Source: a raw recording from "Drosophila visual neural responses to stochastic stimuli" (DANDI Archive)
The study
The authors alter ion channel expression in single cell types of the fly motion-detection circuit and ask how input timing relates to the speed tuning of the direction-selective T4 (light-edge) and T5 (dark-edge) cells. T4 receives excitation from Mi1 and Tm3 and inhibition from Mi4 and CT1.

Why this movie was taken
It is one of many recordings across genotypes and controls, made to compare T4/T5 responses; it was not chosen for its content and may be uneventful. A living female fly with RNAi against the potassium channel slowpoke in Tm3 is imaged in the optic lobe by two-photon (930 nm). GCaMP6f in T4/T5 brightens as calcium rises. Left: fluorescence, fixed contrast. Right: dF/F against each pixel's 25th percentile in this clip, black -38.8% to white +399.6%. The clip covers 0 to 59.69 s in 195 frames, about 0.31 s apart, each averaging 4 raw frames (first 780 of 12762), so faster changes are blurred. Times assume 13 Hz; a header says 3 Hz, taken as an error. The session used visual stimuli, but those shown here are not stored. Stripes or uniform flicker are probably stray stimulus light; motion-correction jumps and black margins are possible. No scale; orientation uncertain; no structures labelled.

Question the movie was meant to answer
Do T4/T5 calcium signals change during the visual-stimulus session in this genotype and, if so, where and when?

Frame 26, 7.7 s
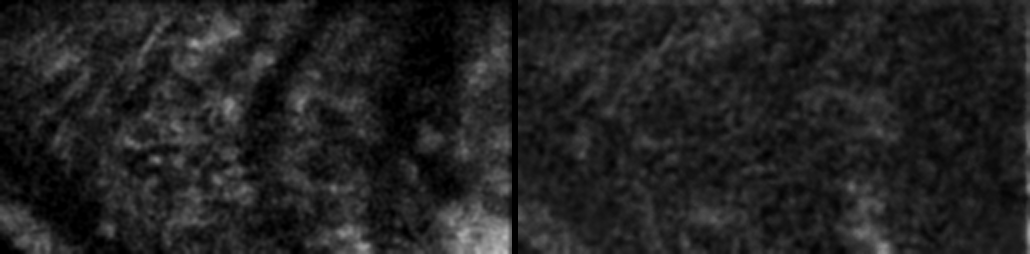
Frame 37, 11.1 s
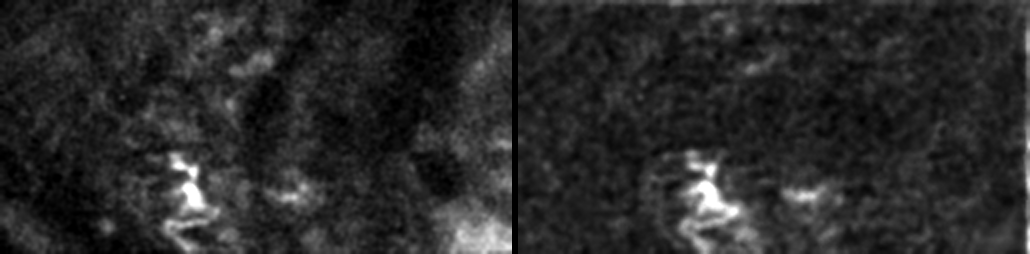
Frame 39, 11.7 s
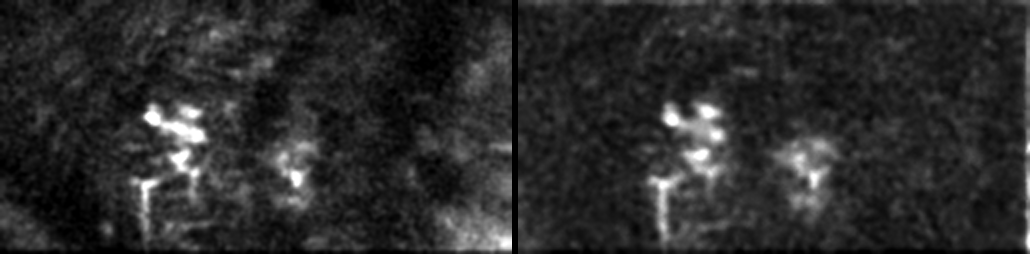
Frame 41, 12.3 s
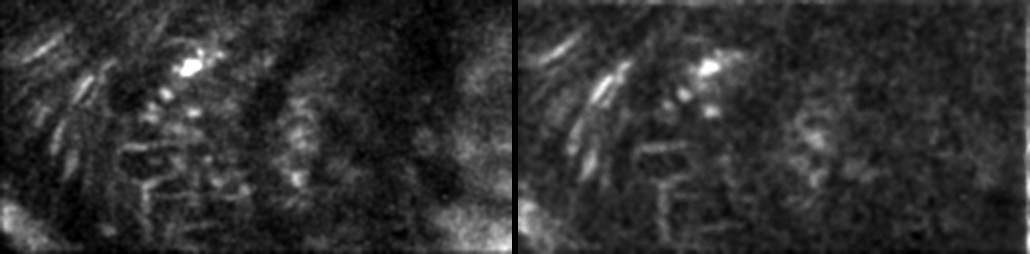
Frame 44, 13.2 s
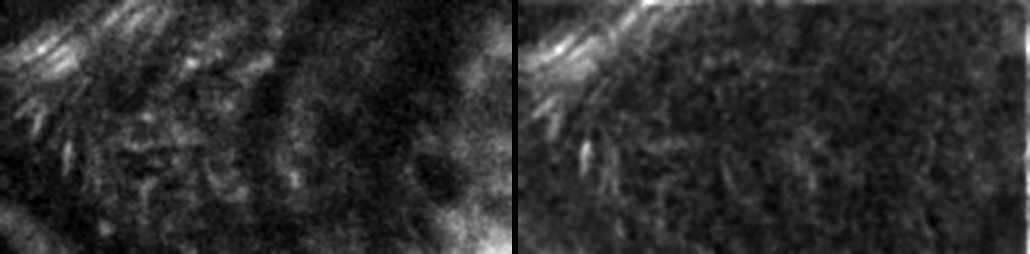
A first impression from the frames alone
A multi-step response sequence replays about 48 s later, almost frame for frame. Seen: the strip rises (7.7-8.3 s), a compact upper focus beside the gap lights (10.2 s), then the inward wave runs (11.1-11.7 s). The same order returns with the strip at 56.0 s, the upper focus at 57.8 s and the inward wave at 59.4-59.7 s. Foci at 59.7 s sit almost on those at 11.7 s. The replay is not exact: foci are brighter at 11.7 s, and the upright arm of the branched neurite is intense then but barely active at 59.7 s. An extra near-border focus fires at 56.0 s only. The strip also recurs at 32 s, but an outward wave follows it, so a 24 s half-cycle with a direction reversal is possible. Inference: this is a repeated stimulus block, and the mismatched sites measure trial-to-trial variability of individual processes. Only two passes are seen, so the period is tentative.

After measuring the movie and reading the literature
Fly motion cells replay one 48-second stimulus cycle
A sequence of light-ups in a fly's motion-detecting neurons comes back after 48 seconds, and the same delay is the strongest repeat in all six flies measured, including two unmanipulated controls, so it is almost certainly driven by a repeating pattern on the screen.

The stimulus log is missing and no stimulus-free movie exists, so what drives this sequence is inferred; that it repeats is measured.

T4 and T5 cells form a map of visual space. An edge crossing the screen should light neighbouring processes in turn, and showing it again should light them in the same order. In this movie the sequence at 7.7-11.7 s returns at 55.7-59.7 s. Correlating every frame with every other gives a peak at 48.05 s (r=0.38; next highest 0.14 at 24 s), beyond a block-shuffle null (p=0.002). Of the 15 frames from 25 to 39, 13 find their best later match in the second pass; two match the 32 s strip better. All 13 foci chosen in the first pass keep their time course in the second, as do 11 of 12 chosen the other way. No frames are duplicated, and in-plane motion does not repeat here.

The same lag is the strongest in 6 of 6 flies: three RNAi, one overexpression, two controls. It depended on removing drift and weighting by activity: without these it led in only 2 of 6. Activity in this fly aligns within a second with each of five others. The event 24 s later matches better played backwards in 6 of 6, so the reader's suspected reversal is supported. Dark pixels brighten and dim in alternate 12 s epochs in 6 of 6.

The simplest reading is light and dark edges sweeping one way and then back. This detail is less secure: the full pattern of travel directions is clean in only 3 of 6 flies, and this fly lacks a clear sweep near 24 s. The brightness steps may be stray light or tonic activity; a paper on a similar set-up says that filters blocked such light.

Two details need correcting. The near-border focus also fired at 27.4 and 33.5 s, so it is not bound to the cycle. The upright arm is weaker in the second pass but active at the same moment. Calling this trial-to-trial variability is untested: there is one partial repeat, and gain, axial movement or clipping of the brightest foci could contribute.

Starting T4/T5 recordings with moving light and dark edges is documented practice elsewhere. The source paper could not be opened, so whether it states this block is unknown. The result helps recover missing stimulus timing and favours the 13 Hz rate, but it is an ordinary stimulus response.

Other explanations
1. Intrinsic rhythm or spontaneous replay: the same 48.0 s lag in 6 of 6 animals, with the main movie's activity aligned within 1 s to 5 of 5 others, speaks against it. About 1%.

2. Duplicated or spliced frames: 0 exact duplicates among all frame pairs. Matched pairs differ more (squared difference 424-462) than adjacent frames (median 180). Below 1%.

3. Motion or motion correction: shifts do not repeat in main, and matched frames align within 1 px. Against this dismissal, shifts repeat weakly at 48 s in some others (0.36 and 0.18 in other5, 0.25 on one axis in other4, 0.23 in other6, 0.21 in other2), so stimulus-locked movement may contribute there. About 2%.

4. Stray light alone: explains field-wide steps but not travelling fine-structured foci. About 1%.

5. A 24 s full period: r is 0.144 at 24.0 s against 0.381 at 48 s in main, and the half-cycle event is better matched reversed in 6 of 6. It is better read as a half-cycle.

6. Movement-evoked or spontaneous activity for the unlocked foci (19-28 s, 27.4 s, 56.3 s): plausible, untested.

7. Processing: four-frame averaging blurs timing below 0.31 s, and the 25th-percentile baseline rescales each pixel, but neither can create a 48 s repeat; the lag analysis used the left panel. The excerpt truncates the second wave at 59.69 s. Fixed contrast clips the brightest foci (up to 0.47% of pixels in the sampled frames; sites at 255), so brightness ratios there are unsafe.

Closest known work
Nearest opened: PMC13211874. T4/T5 recordings always started with ON and OFF edges moving in four directions, used for automated ROI selection and averaged over repetitions; GCaMP6f imaging. Same: an edge block at recording start and the same cells. Differs: another laboratory and stimulus; a 48 s cycle and per-site repeatability were not seen in the passages read. What is left as new: only the recovered 48 s timing for these files, a property of the recording and not a biological finding.

PMC10522332 (opened): T4- and T5-dominant ROIs identified by responses to light versus dark edges, following Agrochao et al. 2020; responses averaged over trials. It says optical filters kept stimulus light out of the images, which, if the set-up is the same, counts against my stray-light reading of the brightness steps. No replay described in the passages read.

PMC5047565 (abstract only): topographic motion map of T4/T5 terminals in the lobula plate, which accounts for travelling activation.

PMC5582866 (abstract only): T4/T5 direction tuning.

PMC8371135 (opened, search words gave no match).

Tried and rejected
Unfiltered, unweighted lag correlation: dominated by drift, 48 s on top in only 2 of 6; slow components were then removed. Pooled site choice mixes in unmatched sites (median r 0.65); split choice used instead. An RNAi-specific replay was rejected because both controls and the overexpression fly show it. A general drop in the second pass was rejected: ratio 0.63 one way, 1.06 the other. Site repeatability is weaker in other6 (60% and 75% of sites above 0.5; 40-50% peak within one frame). No genotype comparison of reliability is claimed. Linear y-time slopes are unreliable in main, other5 and other6. Some block-shuffled curves exceeded the observed peak in the five other flies (p up to 0.030), so no single one of these is decisive; the agreement on one lag is the stronger evidence.

